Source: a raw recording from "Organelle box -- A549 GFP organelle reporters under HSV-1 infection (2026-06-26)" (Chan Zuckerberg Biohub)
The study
Live A549 human lung adenocarcinoma cells, each well carrying one GFP-tagged organelle marker, are left uninfected or given mCherry-tagged herpes simplex virus 1 (HSV-1) at MOI 3 and imaged every 3 h on a spinning-disk confocal.

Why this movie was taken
It is one of 32 infected fields (wells B5, C5) filmed with this marker, alongside 9 uninfected fields (well A5), to collect organelle and virus signals over time; it was not chosen for what it shows. Virus was added at 0 h; the 7 frames are at 0, 3, 6, 9, 12, 15 and 18 h. Top left: GFP-tagged G3BP1, a stress granule marker (maximum projection, which may not span the full cell depth). Top right: label-free phase, one plane. Bottom left: virus mCherry, which fills infected cells, one plane. Bottom right: Hoechst (DNA), one plane. Scale 0.352 µm per pixel. Contrast is fixed, gamma 0.7, and the brightest parts can saturate. There is no correction for bleaching, drift or focus. Cells can move, divide or detach unseen between frames, and fields of one well may overlap.

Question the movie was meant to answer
Do G3BP1 distribution, cell shape, DNA staining and virus signal change over 18 h after virus is added, and if so when and in which cells?

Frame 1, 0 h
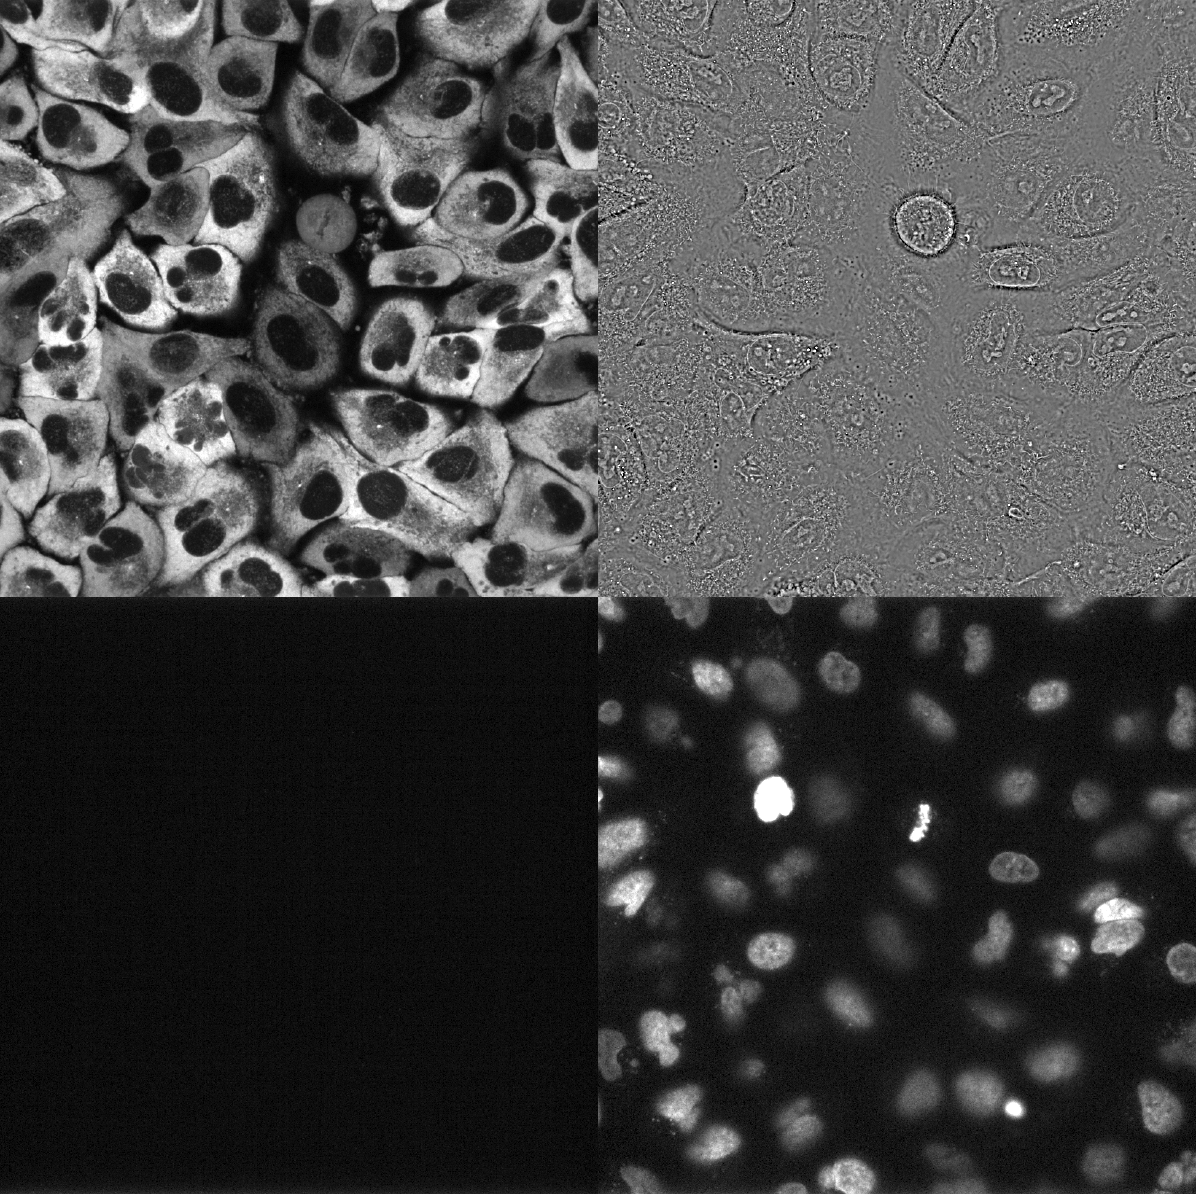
These A549 lung epithelial cells keep G3BP1 dispersed through the cytoplasm, the resting state of an RNA-binding protein that nucleates stress granules. In other work, when eIF2α phosphorylation stalls translation, ribosomes run off and the exposed mRNA condenses with G3BP1 into granules. Double-stranded RNA made during infection can trigger this through PKR, but HSV-1 counters it with vhs from the start, ICP34.5 around viral DNA synthesis and Us11 late, and wild-type strains are not usually seen to accumulate stress granules (PMC4810271). The experiment therefore asks whether infection makes G3BP1 condense or otherwise redistribute, and how that relates to virus expression, nuclear change and cell shape.

At 0 h the cells look unstressed by this marker: G3BP1 is largely smooth and excluded from nuclei, with only a few tiny bright spots that are not convincing granules. Its level differs between neighbours, probably reflecting unequal expression of the tagged protein. No mCherry is detectable, as expected before viral genes are expressed. The cells are flat and mostly in contact, and one rounded cell is in mitosis, its chromosomes aligned in a plate that excludes G3BP1. Many others already have lobed or fragmented nuclei, probably from earlier faulty divisions, so these shapes cannot later be credited to virus. One very bright nucleus is of ordinary size and sits in an intact, spread cell, so its brightness alone does not mark death; a much smaller compact DNA body, about 6 µm across, may be a fragment of a dying cell.

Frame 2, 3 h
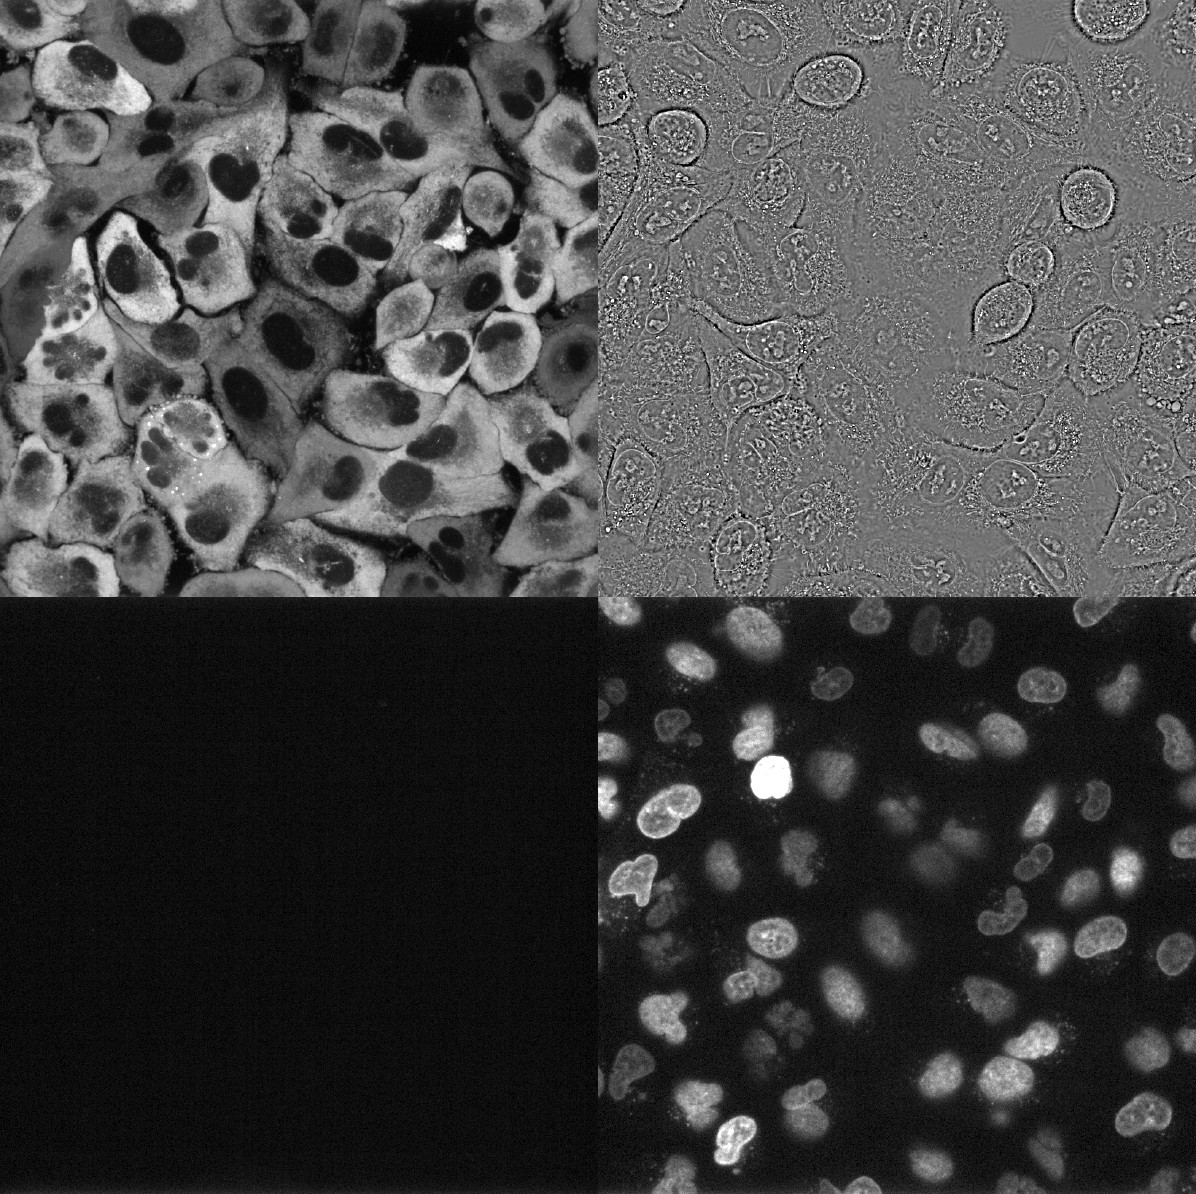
Most cells still hold G3BP1 dispersed, so no general stress-granule response has begun, but two touching cells with multilobed nuclei have condensed it into discrete bright cytoplasmic spots that were absent at 0 h. These are probably stress granules, although some spots along the upper cell's edge could be surface blebs. Virus mCherry remains undetectable even here, so the cause is open: early sensing of virus is possible, but so is stress unrelated to infection in cells that already had abnormal nuclei.

Several cells have also rounded up, standing out in phase with bright, sharp borders. The ones whose DNA can be matched keep interphase nuclei, so mitosis does not explain them. Cells in three uninfected fields stay spread over the same 3 h, while two other infected fields round up like this one, so exposure to virus is the likelier cause than ordinary detachment or movement, although the uninfected layers are sparser. The metaphase cell is gone from its place, and its neighbours have moved into the space; its daughters cannot be identified. Sharper nuclear rims and nucleoli probably reflect focus rather than chromatin change.

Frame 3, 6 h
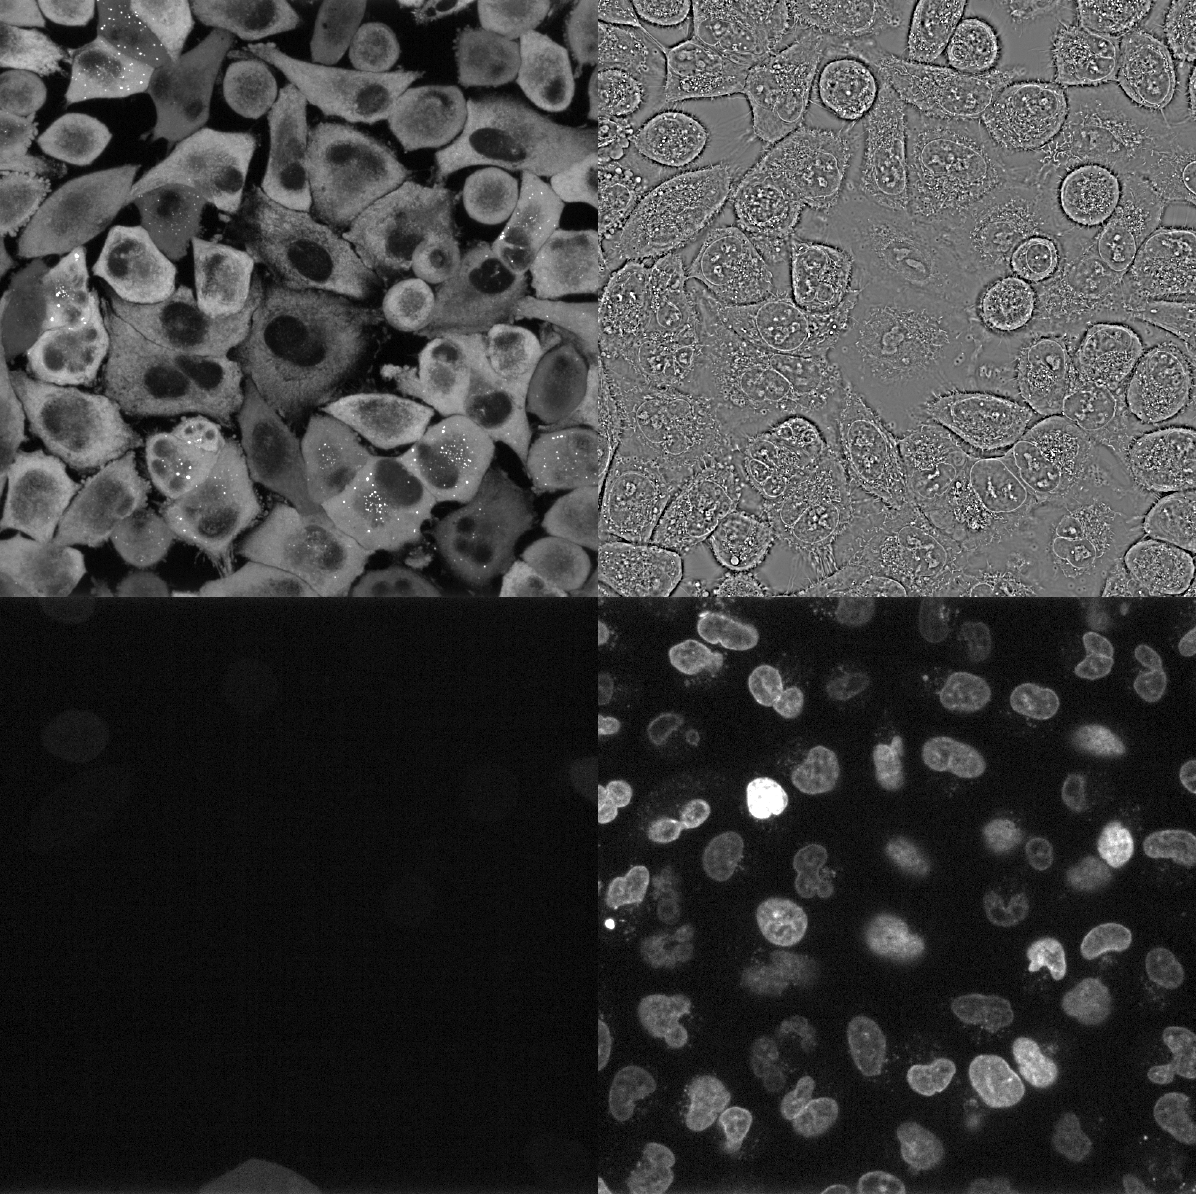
Virus gene expression has now become detectable, and stress granules have spread, but so far in different cells. Faint mCherry fills a handful of cells, brightest in one at the lower edge. Those I can match confidently, some of them rounded, keep G3BP1 smooth. Roughly ten other cells carry discrete cytoplasmic G3BP1 spots without detectable mCherry.

Three touching cells that were smooth at 3 h now hold dozens of granules around their nuclei. Their nuclei are mostly oval or bean-shaped, so abnormal nuclei are not required, weakening that earlier suggestion. The original pair still has spots, now plainly inside the cytoplasm, which favours granules over blebs.

Uninfected fields show no comparable granule-packed cells at this time, so virus exposure of the culture probably drives the condensation. Cells expressing virus may be suppressing it, while granule-bearing cells have sensed virus without strong expression. Bystander stress remains possible, since weak or immature mCherry cannot exclude infection.

Many cells have retracted, opening gaps in the layer, including cells without detectable mCherry. Most nuclei show no consistent DNA change, but one faint expresser already has a DNA rim around a dim interior, a first hint of a viral replication compartment.

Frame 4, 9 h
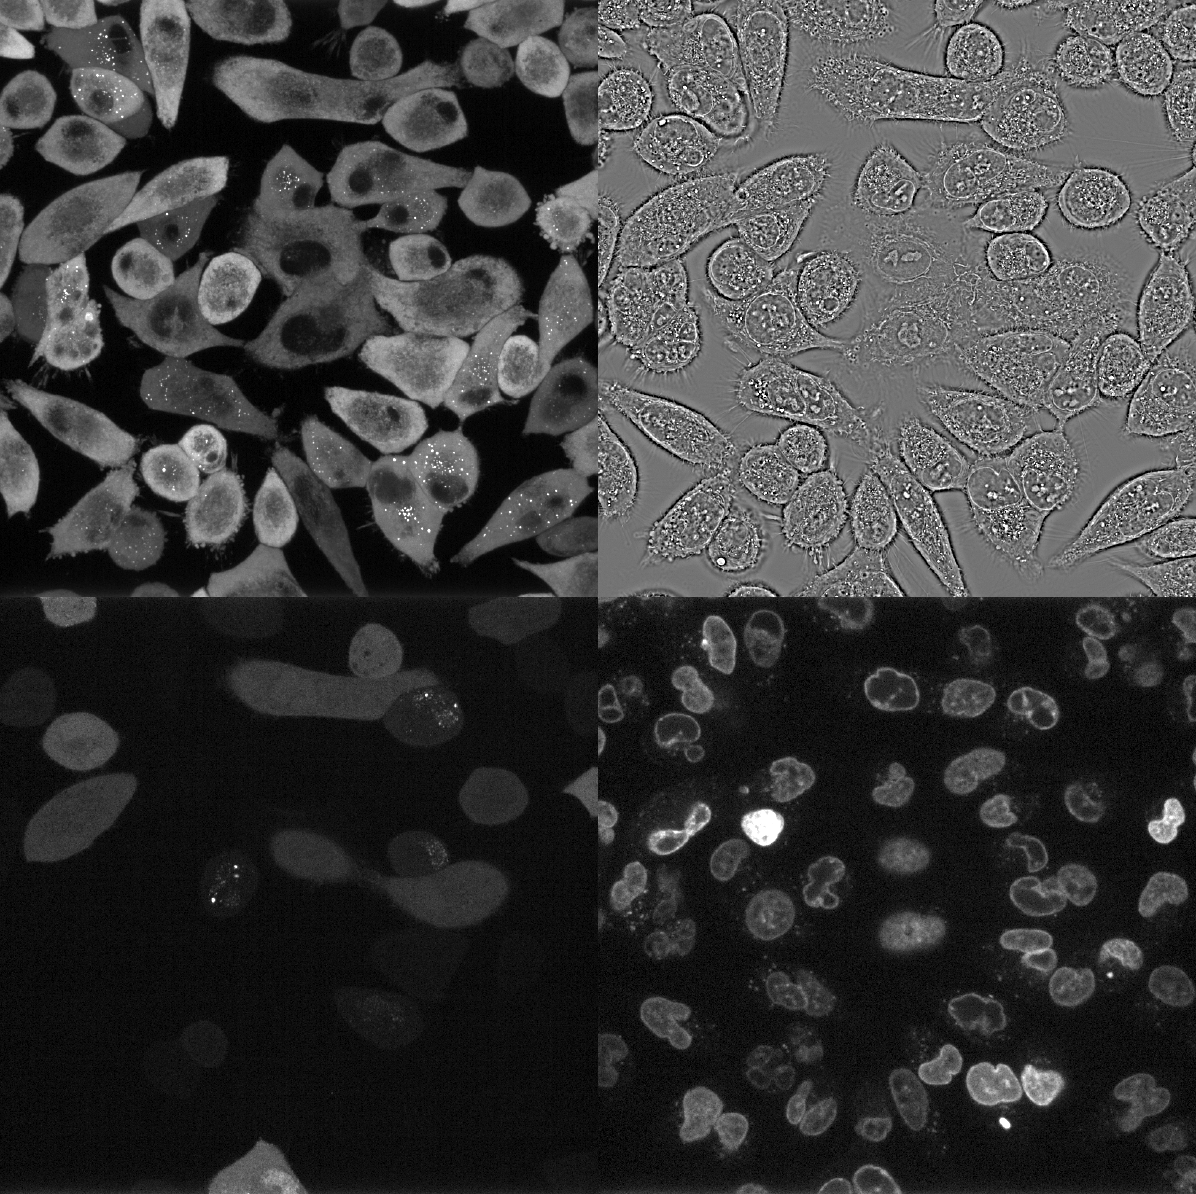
Infection is now spreading through virus gene expression, and it separates most cells into two states. mCherry is clearly visible in well over a dozen cells, and the lower-edge cell that led at 6 h is brighter. The strong expressers all keep G3BP1 smooth, while roughly a dozen granule-bearing cells lack clear mCherry. Two of the three touching granule cells still hold dense clusters, so their stress is sustained. This fits productive infection suppressing granules, probably through vhs, ICP34.5 and Us11.

The two states can also be successive, however. The pair that condensed G3BP1 first, at 3 h, has now turned on faint mCherry and rounded up while keeping a few granules. These cells were therefore probably already infected when they condensed G3BP1, so granules need not mark bystanders; bystander or abortively infected cells remain possible among the others.

Several mCherry-positive nuclei now have a DNA rim around a dim interior, consistent with viral replication compartments pushing chromatin outward. Granule-bearing nuclei mostly stay filled.

A few weak expressers also show mCherry puncta, which lie mostly within the outlines of their nuclei, so they are probably intranuclear viral assemblies. Retraction widens the gaps in both groups, so it does not track detectable expression.

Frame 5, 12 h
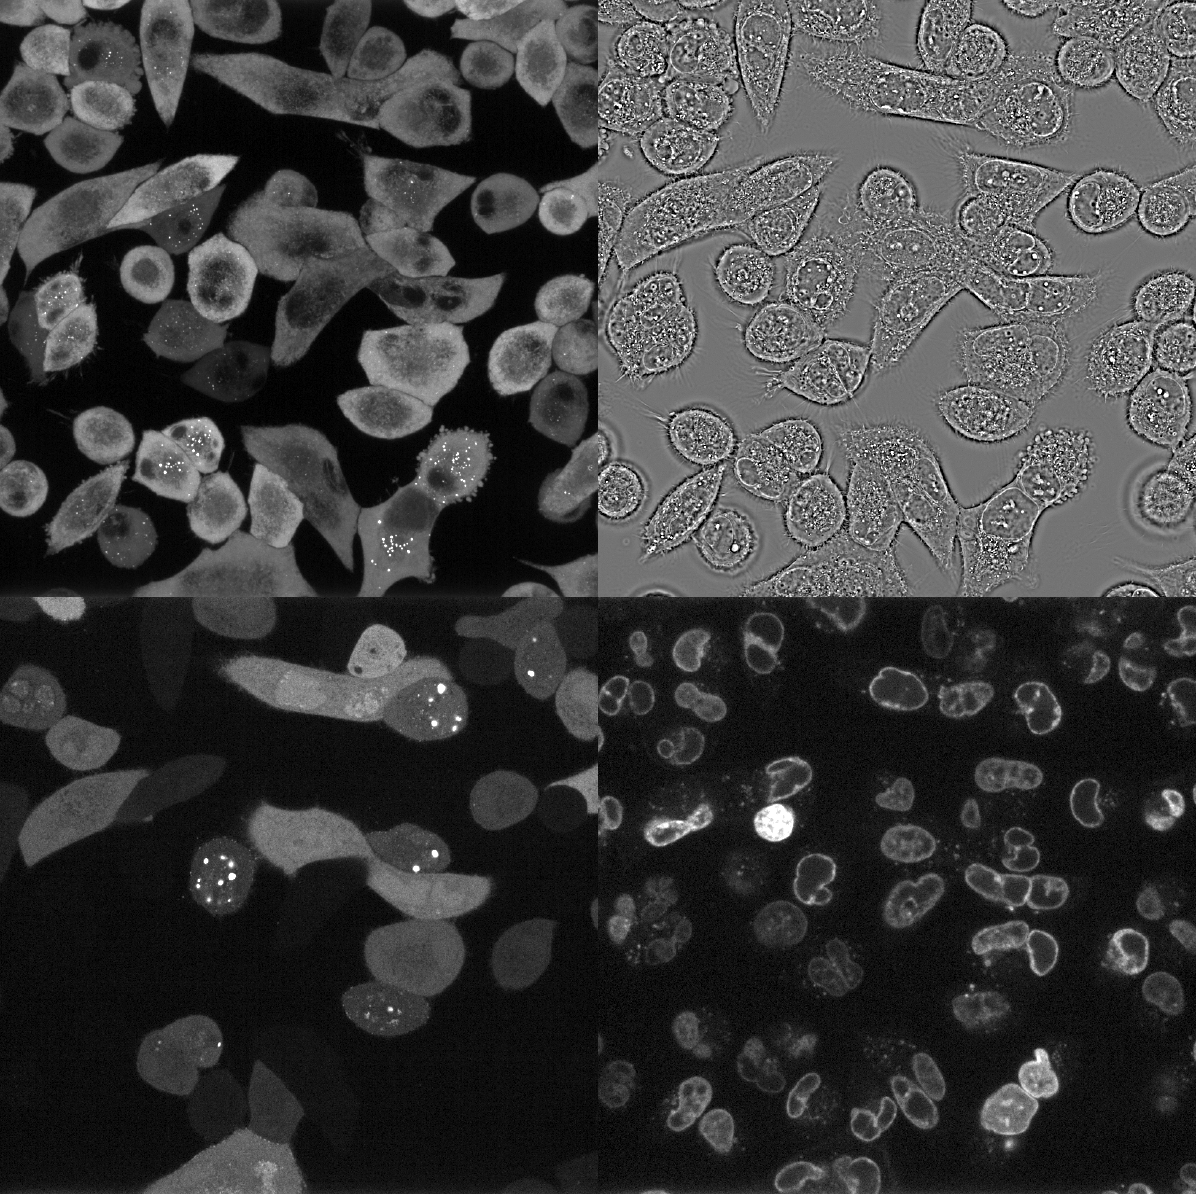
Virus gene expression keeps rising and spreading: more than thirty cells now carry mCherry, many faintly, and earlier expressers, such as the long cell near the top, are brighter. Most strong expressers still keep G3BP1 smooth.

The original granule pair, the first to condense G3BP1 and only faintly mCherry-positive at 9 h, is now the clearest exception. Its mCherry has risen several-fold while its few granules have become dense clusters, so virus expression does not exclude condensation. In these cells granules came hours before detectable virus and grew with it; they may make too little suppressor, or make it too late, to block PKR signalling. The other persistent granule pair, lower right, remains without detectable mCherry, and its upper cell is blebbing.

Fine mCherry puncta have given way to fewer, larger bodies within the nuclear outlines. They are probably intranuclear viral assemblies that grow or merge, although one plane cannot prove it; in other work, poorly tolerated fluorescent tags on the capsid protein VP26 aggregate in the nucleus (PMC3432071), so a tag effect is possible. DNA rims around dim interiors are more common in expressers, consistent with expanding replication compartments. Cells continue to retract, with and without detectable mCherry.

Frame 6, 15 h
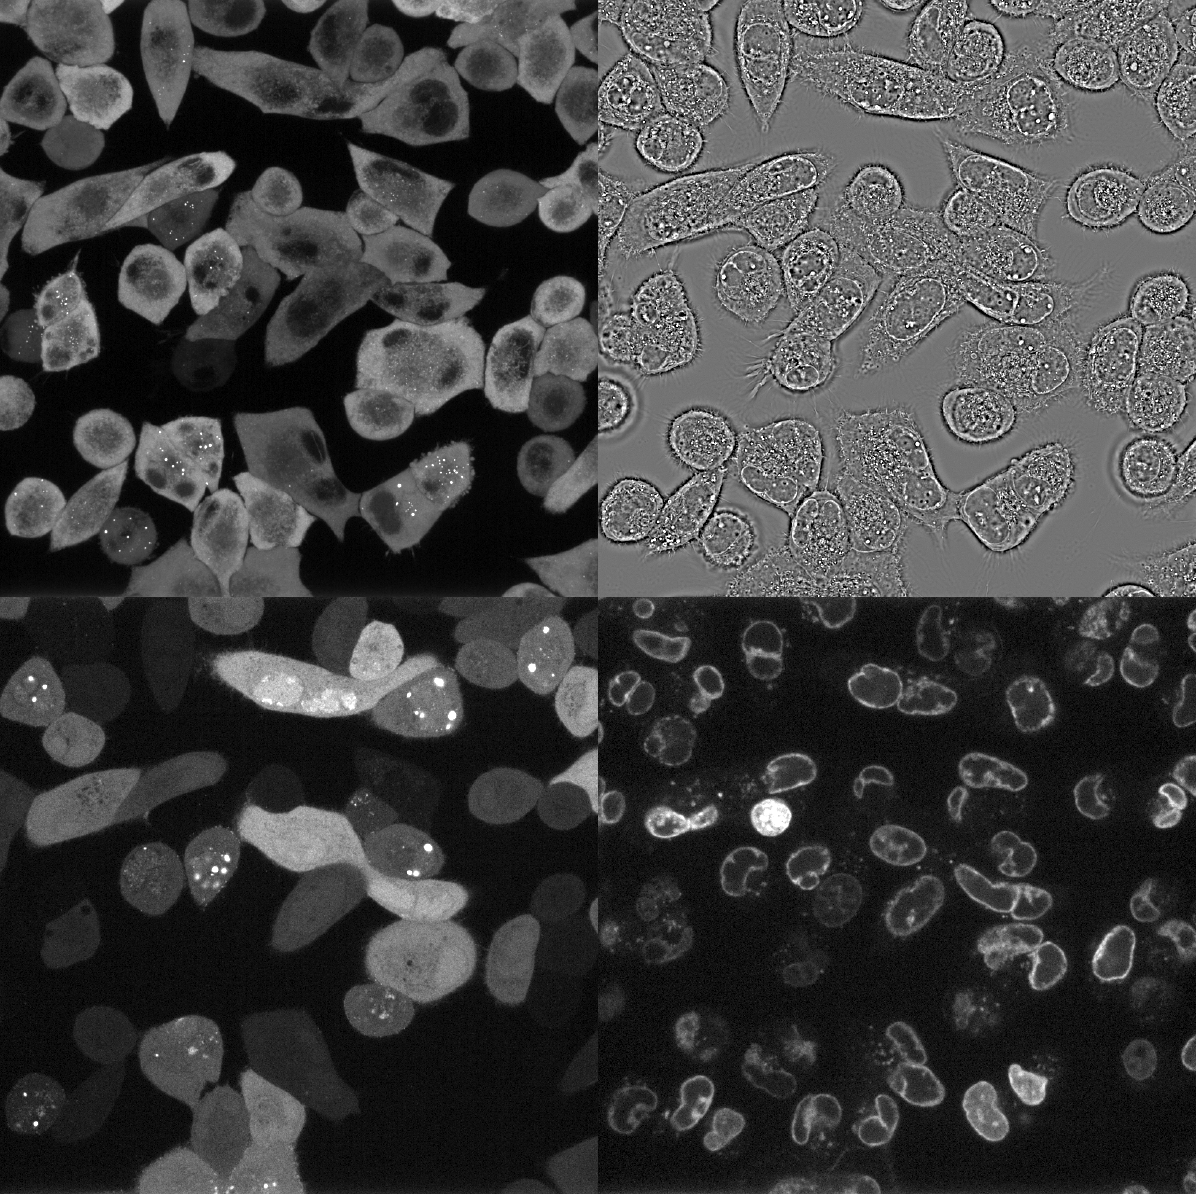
Virus gene expression is still spreading and intensifying, while stress granules recede. More than forty cells now carry mCherry, many faintly, and the long cell near the top has brightened sharply. Its brightest mCherry fills and clumps over both its nuclei, strengthening the case for intranuclear viral assemblies. A rounded cell newly showing mCherry has fine puncta, fitting an early stage before larger bodies.

Granule-bearing cells continue to join the expressers: in another granule-bearing pair with lobed nuclei, at the left edge, the lower cell has now turned on mCherry. The original pair has lost its dense G3BP1 clusters and keeps fewer, scattered granules. Accumulating viral suppressors could be dissolving them late. But granules also thin out in the blebbing cell and its neighbour, still without detectable mCherry, so suppressor build-up may not be the whole explanation; cellular recovery of translation, or infection too weak to detect, could contribute. One cell with nuclear mCherry bodies has instead gained G3BP1 spots, so the decline is not uniform.

The blebbing pair's nuclei stay filled with DNA, the blebbing cell's now smaller, perhaps from injury. Many expressers instead have DNA rims around dim interiors, consistent with sustained viral replication.

